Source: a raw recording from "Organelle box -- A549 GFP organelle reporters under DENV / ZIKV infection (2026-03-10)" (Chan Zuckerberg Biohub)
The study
Live human lung adenocarcinoma cells (A549), each well carrying one GFP-tagged organelle marker, were imaged in 3D every 6 h on a spinning-disk confocal, either uninfected (two wells) or infected with Dengue or Zika virus. The collection allows each marker to be compared across these conditions over time.

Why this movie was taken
It is one field of an uninfected control well (A5), one of 29 control fields with this marker, alongside 16 Dengue and 16 Zika fields. Nobody chose it for what it shows. Left panel: GFP-tagged G3BP1, listed as a stress granule marker, as a maximum projection that may not span the cells' whole depth, shown with gamma 0.7; the brightest parts can saturate. Right panel: label-free phase of the same field, one plane, reconstructed from brightfield. Scale 0.353 µm per pixel. There are only 4 frames, at 0, 6, 12 and 18 h after the first frame, so cells can move, divide or detach unseen between them. Bleaching, drift and focus are not corrected. Fields of one well may overlap and are not independent replicates.

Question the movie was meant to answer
Without virus, how are G3BP1-GFP signal, cell shape and cell number distributed in this field, and do they change over 18 h?

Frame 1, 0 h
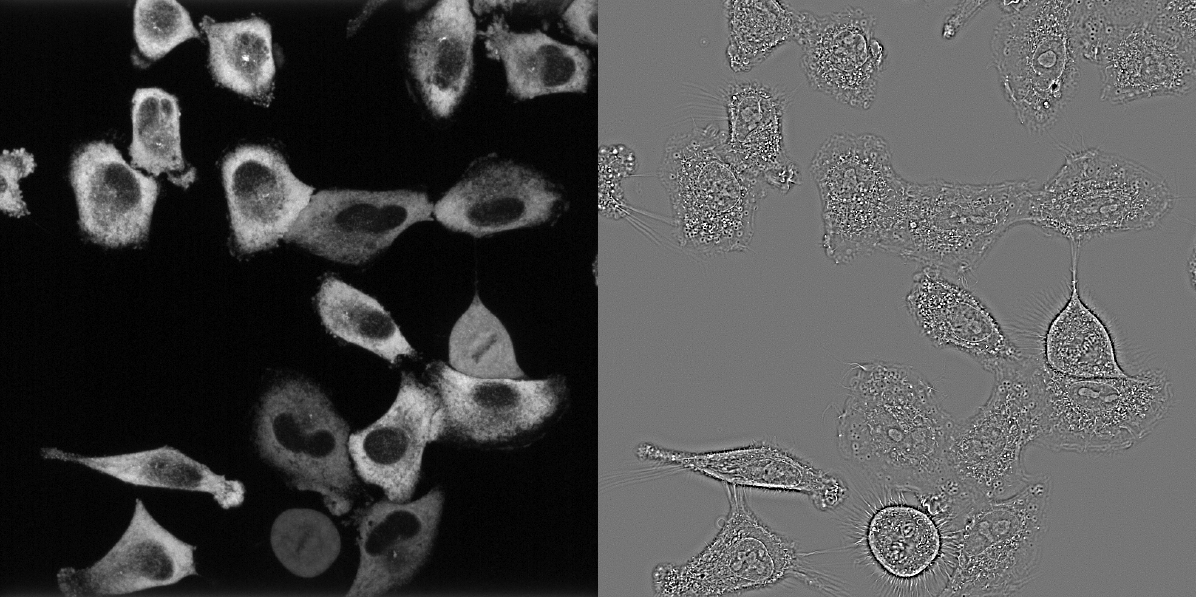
G3BP1 is an RNA-binding protein that normally stays dissolved in the cytoplasm. In other work, when stress stalls translation and ribosomes run off, the exposed mRNA binds G3BP1 and drives it to condense into stress granules. Flaviviruses can interfere with this response, so these uninfected A549 cells show the baseline: how diffuse G3BP1 is, and how cells spread, move and divide without virus.

At this point the population looks largely unstressed and is proliferating. In most cells G3BP1-GFP fills the cytoplasm and is largely kept out of the nucleus, with no field of large granules. Fewer than half of the cells show a small bright focus, usually just one, beside the nucleus; these could be small granules or another compartment, and one marker cannot tell. Signal differs between neighbours, probably through expression level and cell thickness.

Two cells are dividing. The teardrop-shaped cell is in metaphase: its nuclear envelope has broken down, so G3BP1 spreads evenly and is excluded only from a bar of condensed chromosomes. A thin strand still links it to the cell above. The dim round cell near the bottom, ringed by retraction fibres, has no nucleus either, only a fainter, narrow bar free of G3BP1 across its middle, so it is probably in metaphase as well. Several flat cells have paired or lobed nuclei, and the gaps leave room for migration and growth.

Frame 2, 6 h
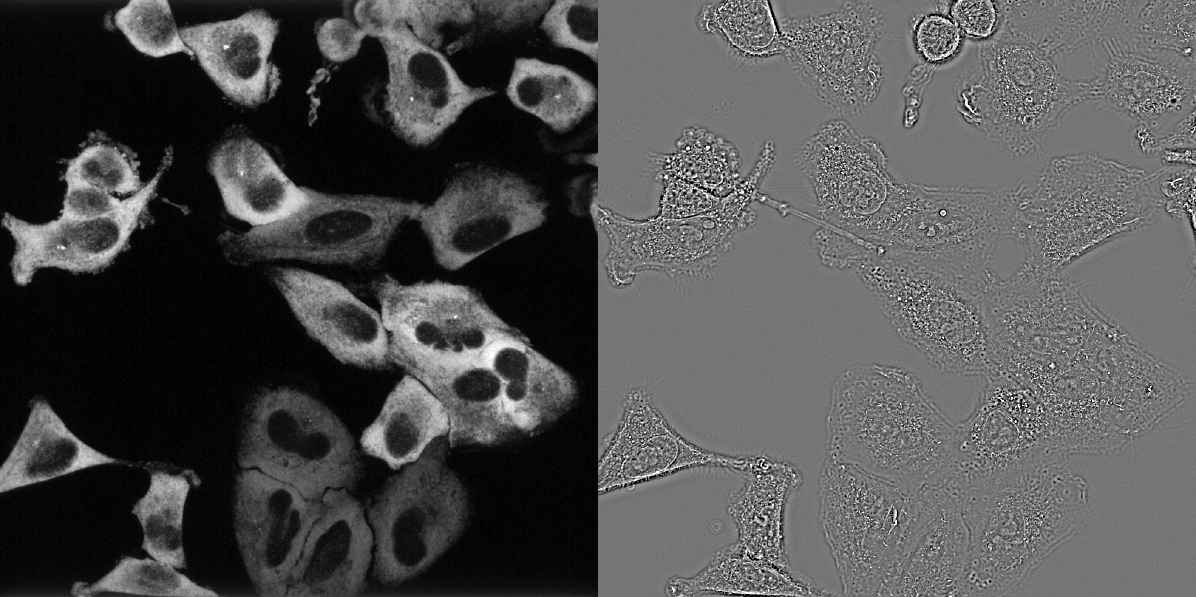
The uninfected cells go on dividing, spreading and migrating without mounting a stress granule response. Where the round cell sat, two flat cells now lie side by side with a narrow gap between them, both as dim in G3BP1-GFP as it was. This supports the earlier guess of mitosis, with the cytoplasmic protein shared between daughters. The metaphase cell has gone too; two lobed nuclei beside an oval one are probably its daughters' next to the older neighbour. Such lobing could reflect imperfect nuclear reassembly, but the division itself was missed. Two touching round cells at the top may be a newer division, or may be detaching.

G3BP1 is again diffuse and cytoplasmic. Several cells still hold only one or a few perinuclear spots, so these look more like a baseline feature than a spreading stress response. The left-hand cells have shifted and changed shape, and a thin strand reaching toward the central pair is probably a retraction fibre left by migration.

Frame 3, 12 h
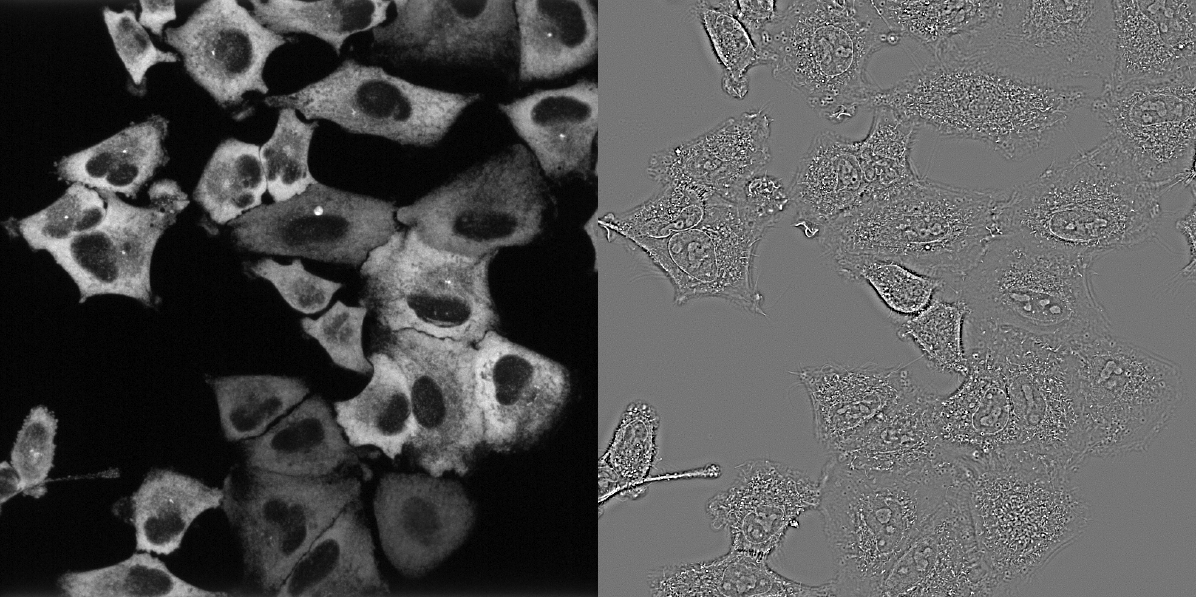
The uninfected population keeps growing, and division is its main activity. The bright cell above the dim spindle-shaped one has given way to two smaller cells of similar brightness with lobed nuclei. The elongated cell below it has become two small, compact cells, and one dim cell in the lower group also appears replaced by two, side by side.

The nuclei of the compact pair exclude G3BP1 poorly, which would fit a recent division, but this sign is not specific. A dim cell at the edge of the lower group has pulled in to a smooth outline, and its single nucleus now holds about half the cytoplasmic signal, against about a seventh 6 h earlier, although it has not divided. A thicker cell with cytoplasm over its nucleus, or one approaching mitosis, would look like this too.

The lobed nuclei in the central group are now mostly smooth ovals, so some lobing is probably a passing stage as nuclei re-form and expand after mitosis. It cannot all be, because the dim cell that has just divided was bilobed at both earlier times. The round pair at the top is gone, but its fate cannot be traced.

G3BP1 stays diffuse. The dim spindle-shaped cell has gained one round body, about 3 µm across, beside its nucleus. Typical stress granules are smaller and numerous, so this may be an aggregate, an unusual condensate or engulfed material; neighbours show no matching response.

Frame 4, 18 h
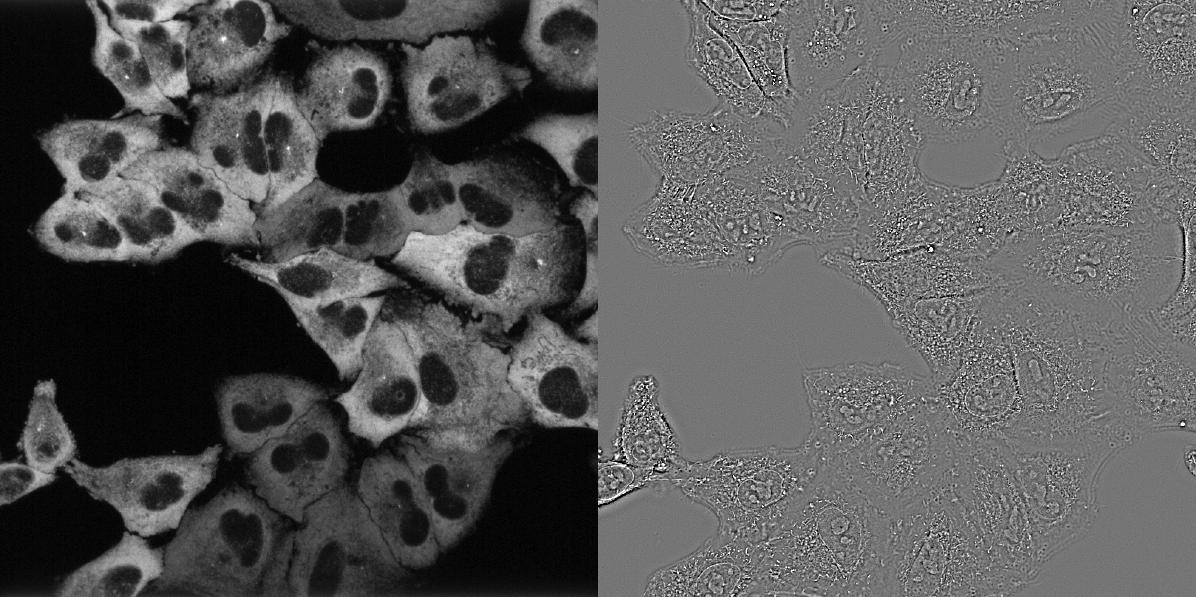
The uninfected population is still dividing, and its daughters are spreading into a more continuous sheet. The two dim central cells have given way to a strip with four nuclei at the same low G3BP1-GFP level, so both probably divided, though not every boundary between sisters is clear. The dim cell that had drawn in its outline in the lower group is replaced by two, so its blurred nucleus was probably a prelude to mitosis. The left-hand group has gone from three cells to four. The elongated bright cell above may also have divided, although a neighbour could have moved in from the edge.

The compact pair has flattened, and its nuclei now exclude G3BP1 sharply. This fits daughters spreading after a recent division, and the sharper contrast may owe as much to thinner cells as to nuclear transport.

Nuclear lobing persists and may run in families. Both dim upper cells of the lower group are now clearly bilobed like their apparent mother, as are the two new dim cells beside them, and the bright pair near the centre is still lobed. Imperfect chromosome segregation or an inherited variation in nuclear shape could explain it.

G3BP1 remains diffuse, with single perinuclear spots in many cells. The round body is gone, perhaps dissolved, degraded or out of range, so this field shows no stress granule response at the four sampled times.

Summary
G3BP1 is an RNA-binding protein that stays dissolved in the cytoplasm while translation is normal. In other work, stress that stalls translation exposes mRNA and condenses G3BP1 into stress granules. These uninfected A549 cells kept G3BP1-GFP mostly diffuse and out of interphase nuclei in all four frames. At 0 h one cell was in metaphase, its envelope open and G3BP1 excluded only from the chromosomes, and a dim round cell was probably in metaphase too. By 6 h two flat dim cells lay in the round cell's place, probably its daughters. At 12 h several single cells appeared replaced by pairs, including a compact pair whose nuclei excluded G3BP1 poorly. By 18 h that pair had flattened and excluded it sharply, consistent with spreading after division, though thick undivided cells also showed weak exclusion. More apparent divisions, together with spreading and migration, turned scattered cells into a more continuous sheet with gaps. Only small perinuclear spots persisted, plus one round body seen at 12 h alone.

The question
Largely answered for this field. G3BP1-GFP was diffuse and cytoplasmic at 0, 6, 12 and 18 h, with roughly threefold differences between dim and bright cells and no widespread stress granules. Bright spots stayed at about 0.4 to 0.5 per 1000 µm² of cell, without a trend. Mean signal within cells fell by about 12%, and by about 15% in two other control fields, while total signal in the field rose by about two thirds, close to the rise in cell number. Spreading into thinner cells or bleaching could explain the fall, so no change in G3BP1 level per cell is shown. Very few pixels saturated. Shape shifted from isolated, spindle-shaped or rounded cells to broad, contacting cells, and cover rose from about 33% to 64% of the field. Cell number rose from about 22 to 27, 31 and 37 by eye, edge cells included. About ten apparent divisions explain most of this, and cells also crossed the edges. Brief granules between frames would be missed. For comparison, one Dengue and one Zika field had about ten times this density of bright spots by 12 h, in a subset of cells, and two other control fields had none of these granule-filled cells.

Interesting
1. Dim and bright G3BP1-GFP families stayed apart: dim cells and their apparent daughters held roughly 0.1 to 0.3 of full scale, bright ones 0.3 to 0.6. Expression may be stably inherited, which matters because G3BP1 excess can itself promote granules. Moderately sure; lineages were inferred and thickness affects brightness. Test: image every 10 minutes, track families, then give arsenite and relate granules to level.

2. Many nuclei are lobed, especially at 18 h. Some lobing seemed to smooth after division, but in two dim families a bilobed mother appeared to give two bilobed daughters. It could reflect post-mitotic reassembly, missegregation, lamina weakness or multinucleation. Lobing is clear, its inheritance likely here, its cause unknown. Test: time-lapse with histone and lamin markers, including parental A549 cells without the tag.

3. The perinuclear spots are usually one per cell, often a doublet or short streak in the zone beside the nucleus, where a centrosome would lie. That position makes centrosome-associated material a good guess, with small condensates or lysosomes as alternatives. The 3 µm body is a separate, single case. Test: co-stain for pericentrin, poly(A) RNA, TIA1 and LAMP1, and try cycloheximide, which blocks classical stress granules. The infected cells' granules need the same care: A549 cells can form G3BP1-containing RNase L-dependent bodies instead of stress granules when they sense double-stranded RNA (PMC10830107).

